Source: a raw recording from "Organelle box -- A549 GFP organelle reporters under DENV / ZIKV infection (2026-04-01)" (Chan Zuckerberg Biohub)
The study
Live human lung adenocarcinoma cells (A549), each well carrying one GFP-tagged organelle marker, were imaged every 6 h by spinning-disk confocal in uninfected, Dengue-virus and Zika-virus wells. The collection allows organelles and cell state to be compared across these conditions; with this marker there are 17 Dengue, 17 Zika and 16 uninfected fields, from two wells each. Nobody chose this field for what it shows, so it may be uneventful.

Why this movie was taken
It is one field of Dengue well C4. Left: GFP-tagged EEA1, marking early endosomes, as a maximum projection that may not span the whole cell depth; gamma 0.7, fixed contrast, brightest parts may saturate. Right: label-free phase of the same field, one plane. Scale 0.352 µm per pixel, no scale bar. Only 4 frames, at 0, 6, 12 and 18 h after the first frame; virus was added a few hours before filming, exact time and dose not given. No channel reports which cells are infected. Cells may move, divide or detach unseen between frames. Bleaching, drift and focus are uncorrected.

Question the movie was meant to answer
In a well given Dengue virus, do the number, brightness or distribution of EEA1 spots, or the cells' shape, number and coverage, change over 18 h, and does any change differ from uninfected fields?

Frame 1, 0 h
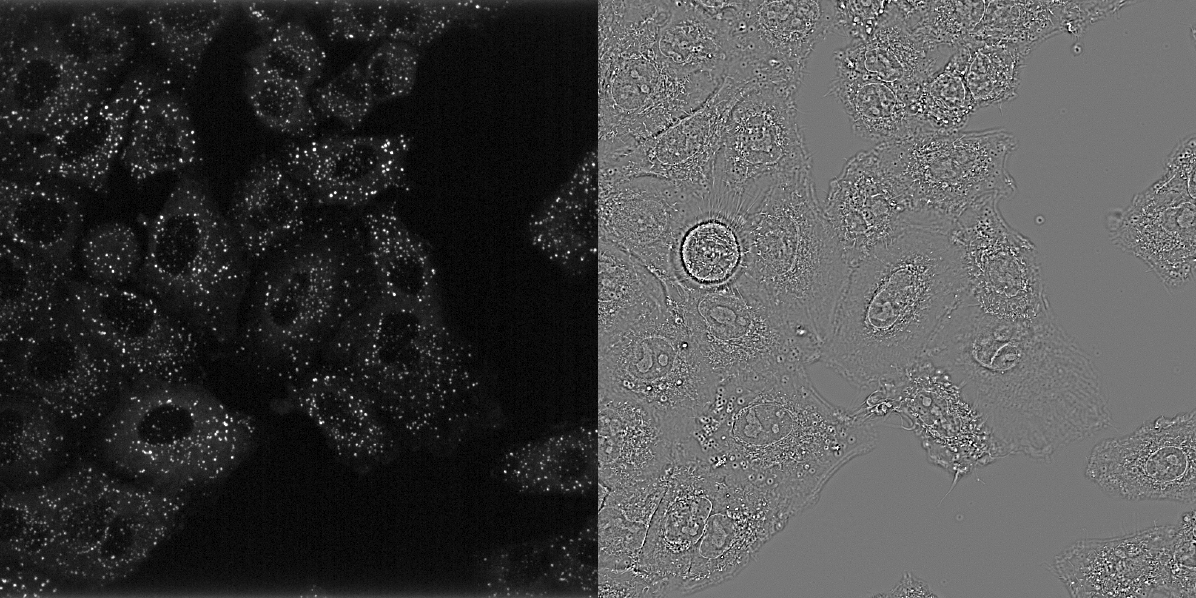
These A549 lung epithelial cells sort incoming cargo through early endosomes. EEA1 cycles between the cytosol and these membranes, where it binds Rab5-GTP and the lipid PI3P and tethers vesicles so they can fuse; cargo then recycles to the surface or moves on to late endosomes. In other work, dengue virus enters mainly by clathrin-mediated endocytosis, passes through Rab5-positive endosomes, fuses in acidified endosomes and replicates on ER membranes. With virus added hours ago, much of the first entry wave has probably passed, so the movie mainly tests whether later infection alters the endosomes or the cells. Nothing here shows which cells are infected.

For now the endosomal system looks intact. Each cell holds many separate EEA1 spots across its cytoplasm, often denser beside the nucleus, over a weak haze that is probably unbound EEA1. The haze spares the nucleus; the few spots over it probably lie above or below. Spot and haze brightness differ between neighbours, as expected if expression varies. The cells form a flat, spread sheet with free edges and open substrate. One rounded cell keeps scattered spots but lacks a clear nuclear void, so it is probably in mitosis, although rounding before detachment is possible.

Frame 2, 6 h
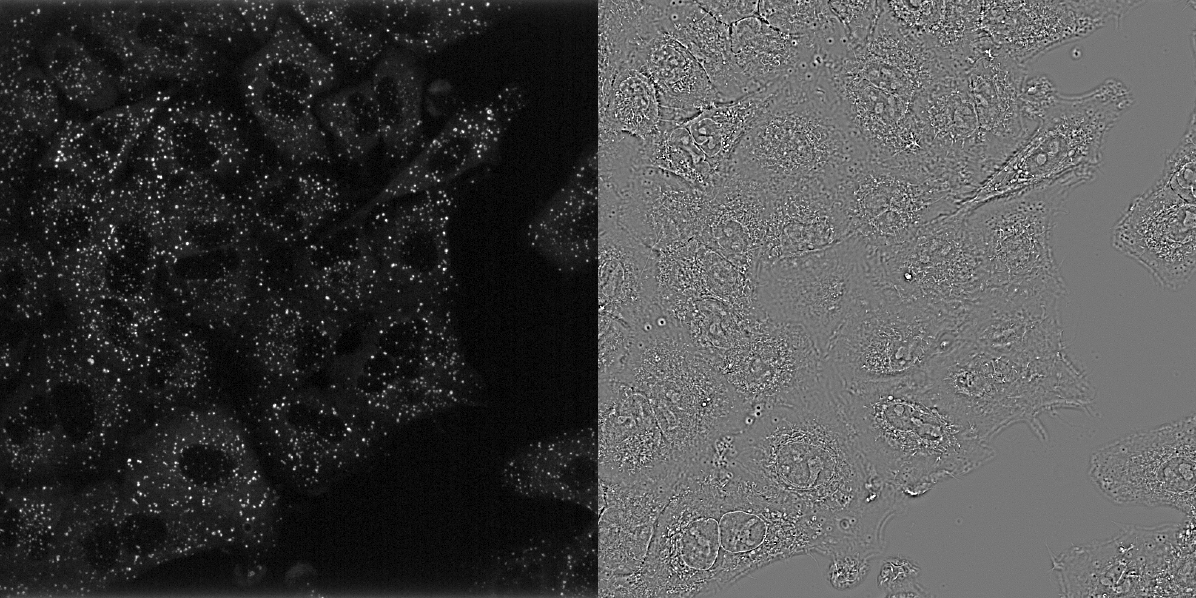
Over these six hours the A549 cells have mainly moved and spread, and their early endosomes still look largely intact. Cells have closed the clefts between neighbouring groups into a more continuous sheet, raising coverage from about 72% to 82% of the field. At its free edge, one elongated cell reaches onto open substrate with a broad leading tip, while thin fibres lower on the margin suggest local retraction. Actin-driven migration, helped by proliferation, probably explains this and needs no viral effect.

The rounded cell is gone, and flat cells with two nuclei side by side occupy its place. That fits completed mitosis with re-spreading daughters, but detachment remains possible because division went unseen. Bright EEA1 spots now crowd around these close-packed nuclei, perhaps simply because cells are packed there.

Elsewhere EEA1 forms many separate spots around dark nuclei, without general collapse toward the nucleus. The large, hazy cell, probably the same one, spreads its spots more evenly than before. It also holds one round vacuole about 3 µm across that excludes the haze and carries a weak EEA1 rim, perhaps a macropinosome or swollen endosome. Small, granular rounded bodies beside the sheet may be dying cells or shed fragments, but infection cannot be inferred from them.

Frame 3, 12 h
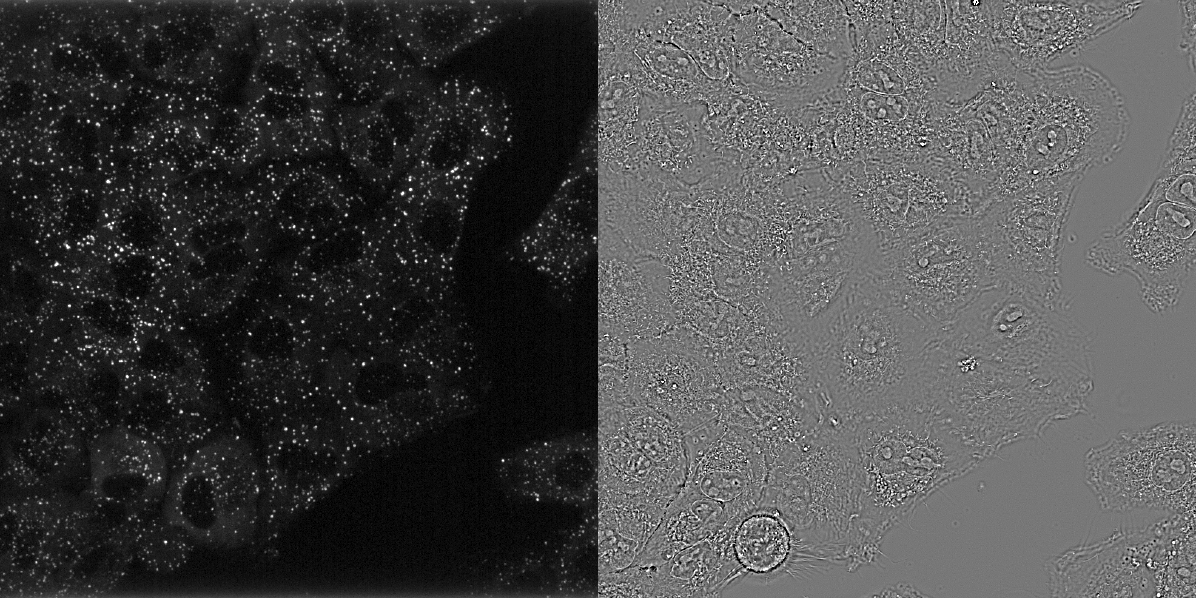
The A549 sheet is still rearranging and expanding, though more slowly (coverage about 82% to 85%), and its early endosomes show no field-wide disruption. Where the large hazy cell lay, two smaller cells now sit side by side with similarly raised EEA1 haze. The simplest reading is that it divided and each daughter inherited its high cytosolic EEA1 level, although division went unseen. The vacuole seen in that cell at 6 h is no longer evident. Nearby, another cell has rounded up, leaving thin retraction fibres on the substrate. That fits mitotic rounding, though early detachment is possible.

At the free edge, the elongated cell has probably broadened into a fan with a wide, thin lamella, consistent with actin-driven spreading. The granular bodies beside the sheet are mostly gone, probably washed or drifted away, so they do not indicate mounting death.

EEA1 remains in separate spots around dark nuclei. The crowd of brighter spots between several nuclei, already present at 6 h, persists with about the same number of bright spots, perhaps through local clustering or cell packing. This patchiness does not identify infection.

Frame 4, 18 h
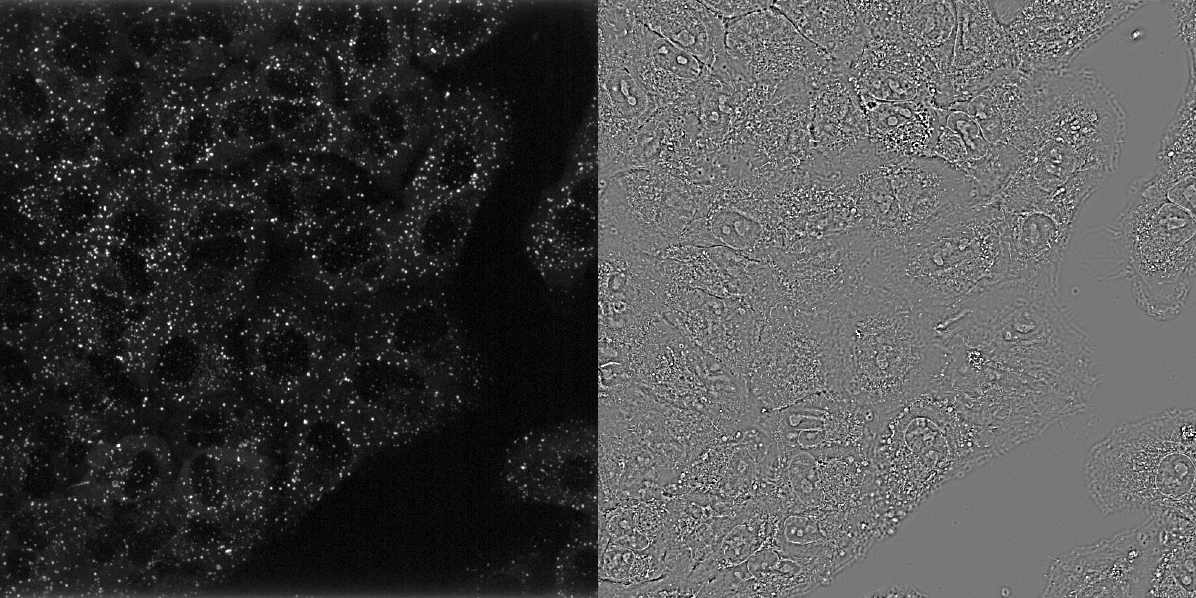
Over the last six hours the A549 sheet has become somewhat more crowded while its early endosomes stay largely intact. The rounded cell is gone and flat cells, with new nuclei in view including two pressed side by side, fill its place. That favours completed mitosis over detachment, though division itself again fell between frames. Across the gap, a neighbouring cell has pulled back its pointed extension, leaving fine fibres, while the main sheet edge has barely moved (coverage about 85% to 86%). The neighbour's retraction looks like ordinary, reversible protrusion.

The bright EEA1 crowd between nuclei has changed shape as the cells rearranged but has not dispersed, with at least as many bright spots as before. It is therefore a lasting local pattern, without collapse onto one nucleus. The two hazy cells remain side by side, and one now holds an EEA1-lined ring roughly 2 µm across, probably an enlarged endosome or macropinosome. A thin EEA1-positive streak about 7 µm long lies at that cell's edge and may be a tubule or aligned vesicles. One such ring cannot indicate infection.

Over 18 h, this field shows growth and movement without obvious cytopathic loss or endosome collapse. EEA1 spots per covered area changed little, from about 7.2 to 7.6 per 100 µm², and their typical brightness was steady.

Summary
EEA1 binds Rab5-GTP and PI3P on early endosomes and tethers them for fusion, so its spots report where A549 cells sort incoming cargo, and its haze probably reports unbound EEA1. At 0 h flat cells carried many separate spots around dark nuclei, and one cell was rounded. By 6 h the cells had filled the clefts between groups, two nuclei lay side by side in the rounded cell's place, an elongated cell reached onto open substrate, and a large hazy cell held a 3 µm vacuole. By 12 h the elongated cell had probably spread into a fan, two hazy cells lay where one had been, and another cell had rounded on retraction fibres. By 18 h flat cells filled that place too, and the sheet was somewhat more crowded. Mitosis probably explains these episodes, though no division was caught. EEA1 stayed in separate spots throughout. A bright crowd between nuclei appeared by 6 h and persisted, changing shape, to 18 h. The field shows growth, migration and ordinary endosome rearrangement, with no obvious cell damage.

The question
The movie answers this partly. Coverage rose from about 72% to 82% by 6 h, then only to 86% by 18 h. Shapes changed through spreading, rounding and protrusion, without widespread shrinkage or loss. EEA1 spots stayed near 7.2 to 7.8 per 100 µm² of covered area, with steady brightness and no collapse toward nuclei. Three uninfected fields from two wells look alike by eye, with separate spots and cells that round up, and their spot densities (6.6 to 9.4) overlap. Two differences are hints only. From 6 to 18 h the free edge advanced at about 0.1 to 0.4 µm/h in this and two other dengue-well fields, against 0.5 to 1.1 µm/h in the uninfected ones. Spot density rose 8 to 22% over 18 h in uninfected fields but changed by −4 to +6% in dengue-well fields, perhaps because uninfected sheets packed more. With three fields per condition, two wells each, unequal crowding and no infection marker, neither can be credited to dengue. Bleaching, focus and saturation could also hide small changes. All 17 dengue and 16 uninfected fields, with an infection marker, would decide.

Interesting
1. The two hazy cells at 12 h probably inherited a high cytosolic EEA1 level from one mother. That mother held a vacuole about 3 µm across with a weak EEA1 rim at 6 h, and one of the pair holds an EEA1-lined ring of roughly 2 µm at 18 h. Perhaps excess EEA1 promotes endosome fusion, or these cells take up macropinosomes; elsewhere an EEA1 chimera mimicking monoubiquitination makes giant endosomes (PMC3673817). Shared origin is moderately likely; the link to vacuoles is a guess. Imaging every few minutes with dextran uptake, and comparing haze with vacuole frequency, would test both.

2. The rounded cell at 0 h keeps scattered, separate EEA1 spots. If it is mitotic, early endosomes stay dispersed and could be shared between daughters. In U2OS cells some RAB5 endosomes move on the spindle, but EEA1 overlaps RAB5 less there than in the surrounding mitotic cytoplasm (PMC6163544), which fits. The spots are clear; mitosis is probable. A DNA dye and faster imaging through division would test it.

3. Between 0 and 6 h concave margins, mostly the clefts, advanced by about 20 µm, while outward-bulging edges moved about 1 µm. In other epithelia concave edges close by actin purse-strings and convex edges crawl by lamellipodia (PMC12527913), but crowding may simply fill gaps here. The pattern is clear but its cause is not. Edge curvature could be tracked with an actin marker, with division blocked, in infected and uninfected wells.

